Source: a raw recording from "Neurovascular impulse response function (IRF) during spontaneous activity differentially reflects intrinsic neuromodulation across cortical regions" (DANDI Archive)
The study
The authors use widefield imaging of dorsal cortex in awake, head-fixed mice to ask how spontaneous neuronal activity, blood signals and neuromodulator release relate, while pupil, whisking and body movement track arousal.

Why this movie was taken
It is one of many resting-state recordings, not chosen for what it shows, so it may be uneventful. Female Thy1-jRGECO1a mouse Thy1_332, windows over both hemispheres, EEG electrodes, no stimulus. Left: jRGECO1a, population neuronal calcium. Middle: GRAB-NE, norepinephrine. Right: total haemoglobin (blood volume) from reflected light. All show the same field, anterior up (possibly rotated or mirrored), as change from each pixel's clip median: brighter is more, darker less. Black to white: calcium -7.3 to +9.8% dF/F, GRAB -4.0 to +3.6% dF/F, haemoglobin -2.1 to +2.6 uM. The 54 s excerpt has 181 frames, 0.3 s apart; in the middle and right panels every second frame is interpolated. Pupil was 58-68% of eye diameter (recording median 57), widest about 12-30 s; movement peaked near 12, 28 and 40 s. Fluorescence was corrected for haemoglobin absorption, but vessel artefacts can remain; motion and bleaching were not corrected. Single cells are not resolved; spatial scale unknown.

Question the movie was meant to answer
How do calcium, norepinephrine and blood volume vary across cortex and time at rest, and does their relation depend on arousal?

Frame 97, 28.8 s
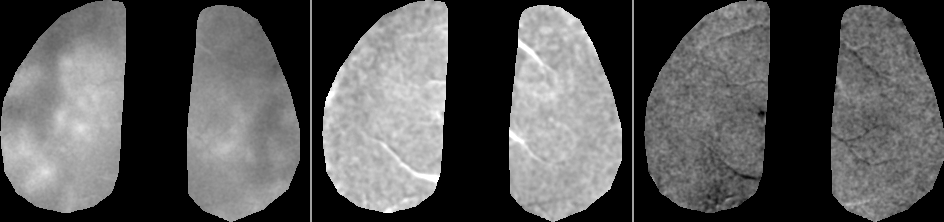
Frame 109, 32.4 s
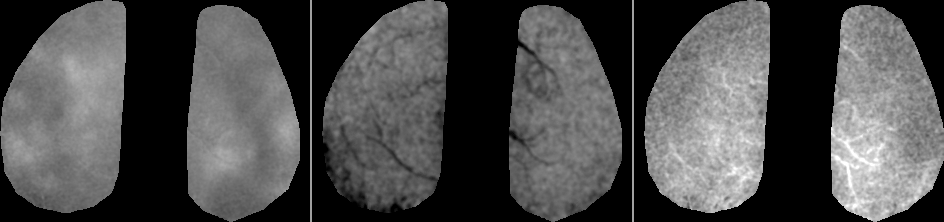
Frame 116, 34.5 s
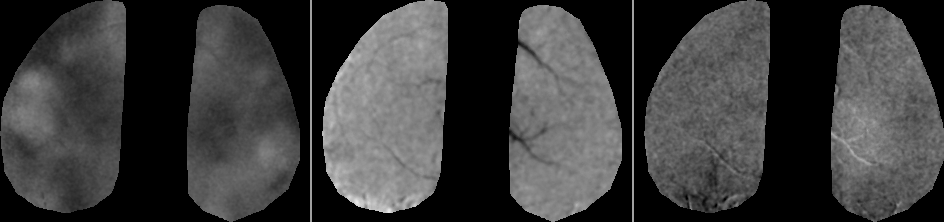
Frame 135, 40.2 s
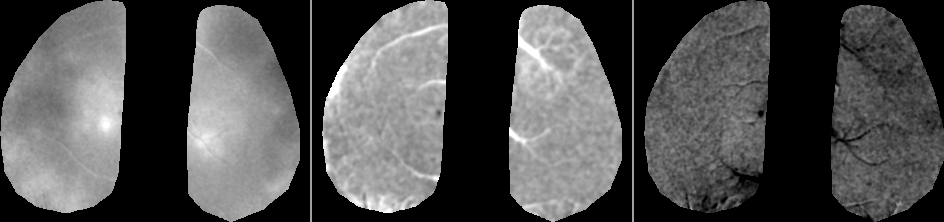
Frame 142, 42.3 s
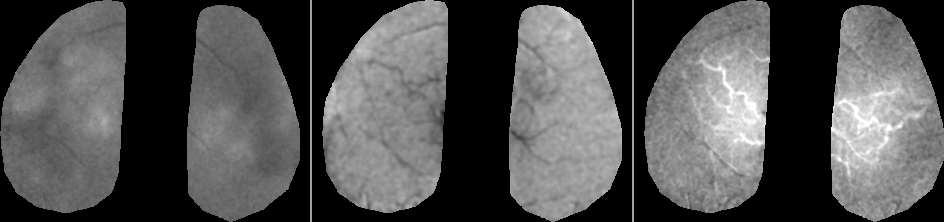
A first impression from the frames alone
Dilation size does not scale with burst size; arterioles that start depleted fill more. The 30.6 s calcium burst is at least as strong as the 40.2-41.4 s activity and covers far more cortex. Its blood response by 32.4 s is mostly diffuse, with faint medial branches. The weaker, more restricted 40-41 s activity is followed by saturated winding arterioles at 42.3 s. The 12.6 s burst also began from depleted arterioles (11.4 s) and produced a very strong filling by 14.1 s. Before the 29-30 s sequence, blood was nearer median. Inference: prior arteriolar tone, perhaps set by norepinephrine, may set the gain of local coupling, so norepinephrine could prime the response as well as oppose it. Alternatives are saturation, a blood-pressure difference, or summation with a rebound from constriction.

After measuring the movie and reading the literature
Starting blood level does not explain arteriole filling
In one resting mouse, a shorter burst of brain activity was followed by small-artery filling at least as high as a longer one, but the arteries were emptier before the longer burst, so the idea that emptier arteries fill more fails here and the unusually strong filling stays unexplained.

Two tests come out against simple stories. The reader's rule, that emptier arterioles fill more, fails on its own example. My alternative, a local response added to a cortex-wide fluctuation, also fails to predict the one event that makes the example striking.

What is seen. In one mouse, the burst at 39-42 s had about half the calcium integral of the burst at 28-33 s [11]. Arteriolar blood volume nevertheless peaked higher on the left (2.32 vs 1.75 uM) and about equally on the right (2.34 vs 2.20) [10]. The left difference survives every mask tried [24] and is a lower bound, because 56% of those pixels are clipped at the later peak and 3% at the earlier one [33]; the right cannot be ranked. Part of the reader's contrast came from frame choice: bright branches are present at 31.8 s, before the 32.4 s frame [2]. Over the whole field the larger burst gave more blood [10, 24].

The depletion rule. Arterioles were emptier before the earlier burst in 2 of 2 hemispheres (-1.07/-1.09 vs -0.29/-0.86 uM) [11]. Over 26 bursts in five movies, prior blood level had no detectable effect on peak (-0.05, interval -0.38 to 0.46), while burst integral did (0.15, 0.09 to 0.37) [32]. The interval leaves room for a modest effect.

What moves the arterioles. Adding blood from lateral and anterior cortex to calcium raises cross-validated R2 from 0.11/-0.15 to 0.69/0.50 [32]. Rises of 2.2-3.2 uM occur without bursts, with large control-region rises [24, 33]. This agrees with superposition of ongoing and evoked blood signals in anaesthetised rodents (PMC3488699) [29]. Whether the shared signal is systemic, vasomotor, or partly motion or illumination is untested. Held out, the 42 s event is predicted at about 1.2 uM but reached at least 2.3, in both hemispheres and with four control regions [32]. A finding that filling followed calcium block by block did not beat a null (p 0.105) [32].

Norepinephrine is a candidate for that excess: GRAB was higher during the later burst [11] and fell around the filling. But blood peaked while GRAB was still 1.1% [31], a norepinephrine term leaves about 0.7 uM unexplained [19], and GRAB mirrors haemoglobin in 2 of 2 movies of this mouse and 0 of 4 from other animals [15], so imperfect haemoglobin correction is possible.

Could processing produce it? Clip-median subtraction cannot reverse the ordering within a pixel. Clipping hides true peaks, interpolation halves the blood sampling rate, and the 54 s excerpt supplies only three strong bursts. The source paper was not readable; its abstract already reports that calcium alone is insufficient at high arousal [3]. Low interest: the mismatch is real, the depletion rule unsupported, and the cause of one strong filling open.

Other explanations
1. Prior depletion raises gain (the reader's idea), about 0.05. FOR: the 12 s event; raw r(pre, peak) negative in main (-0.46, 4 bursts) and other5 (-0.29, 11). AGAINST: sign reversed in 2 of 2 hemispheres for the key pair [11]; pooled 26 bursts, hemispheres averaged, coefficient -0.05 (CI -0.38 to 0.46) against 0.15 (0.09 to 0.37) for burst integral [32]. The interval is wide, so a modest effect is not excluded.

2. Norepinephrine constricts during the burst and its decline releases filling, about 0.2 for the 42 s event. FOR: GRAB higher during the later burst (0.72/0.78 vs 0.24/0.43 %) [11]; about 1.6% at 40.8-41.4 s, then 1.1 at 42.0 and -0.25 at 42.6 as blood jumped [31]; NE raises in-sample R2 to 0.54/0.36 [19]. AGAINST: blood is already at its peak at 42.0 s while GRAB is still 1.1%; the NE model still leaves +0.7 uM at 42 s [19]; zero-lag GRAB-blood anticorrelation occurs in 2 of 2 movies of this mouse (-0.49, -0.77) and in 0 of 3 other-animal calcium movies (-0.08, -0.11, 0.03) and 0 of 1 mutant (+0.07) [15], so residual haemoglobin absorption in this mouse's GRAB is an open alternative. No adrenergic-blockade movie was available.

3. Ceiling or nonlinear response to burst duration, about 0.3 for the contrast. Untestable with clipped data; the unsaturated left side after the earlier burst (3% clipped, 1.75 uM) [33] argues against a ceiling there.

4. Display clipping and frame choice alone, about 0.1. They explain 'mostly diffuse' and the right side's tie, not the left difference [24, 33].

5. Shared fluctuation alone for the contrast, about 0.25 (see best explanation). Remaining about 0.1: other or unknown.

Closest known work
PMC3488699 (opened, passages [29]) is nearest: anaesthetised rodents, total haemoglobin, whisker stimulation, 1404 trials from 6 animals. Evoked size depends on phase and size of the pre-stimulus blood fluctuation (R = 0.44 for size), attributed to linear superposition of ongoing and evoked signals. Same: prior blood state alters peak size. Differs: anaesthetised, stimulus-driven, no calcium or NE. Left as new: only one spontaneous awake event (42 s) that exceeds what superposition predicts here.

PMC10923894 (opened, passages [20]): awake mice; noradrenergic ablation both weakened and enhanced functional hyperaemia, and constriction redistributing flow to active areas is discussed. Differs: ablation, evoked, single arterioles.

PMC4692513 (opened, passages [28]): humans; absolute flow response constant across baseline, fractional response smaller at high baseline. Differs: hypercapnia, flow.

PMC7556878 (opened, passages [21]): manipulating pyramidal cells little affected locomotion-evoked dilation, so pyramidal calcium need not set filling. Not a test of pre-burst tone.

PMC7758068 (not opened; abstract in search [13]): arousal state alters blood volume and coupling.

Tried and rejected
- First regression over 37 bursts (hemispheres counted separately; pre 0.16, CI -0.49 to 0.76; integral 0.56, 0.39 to 0.75) [19], replaced by 26 bursts with hemispheres averaged [32]; same conclusion, smaller integral effect in different (not standardised) units.
- In that first regression the norepinephrine term for mean filling in other movies was negative (-0.69, CI -1.45 to -0.07) [19], a result in favour of norepinephrine opposing filling; uncorrected for multiple tests.
- In-sample IRF R2 of 0.81/0.73 [19] replaced by cross-validated 0.69/0.50 [32].
- Claim that calcium-rich places filled more: withdrawn, p 0.105 [32].
- Regression to the mean: without bursts, lower troughs precede bigger rises (L r -0.68, n 11; R -0.31, n 10) but not higher peaks (L -0.08, R 0.31) [24]. Mean rise with a burst is larger (2.60 vs 1.48 L; 3.07 vs 2.14 R) [24], so bursts do matter.
- No duplicate frames in any movie [15].
- Not possible: unclipped full recording, fixed optogenetic drive, blood pressure, motion check against raw frames, adrenergic blockade.

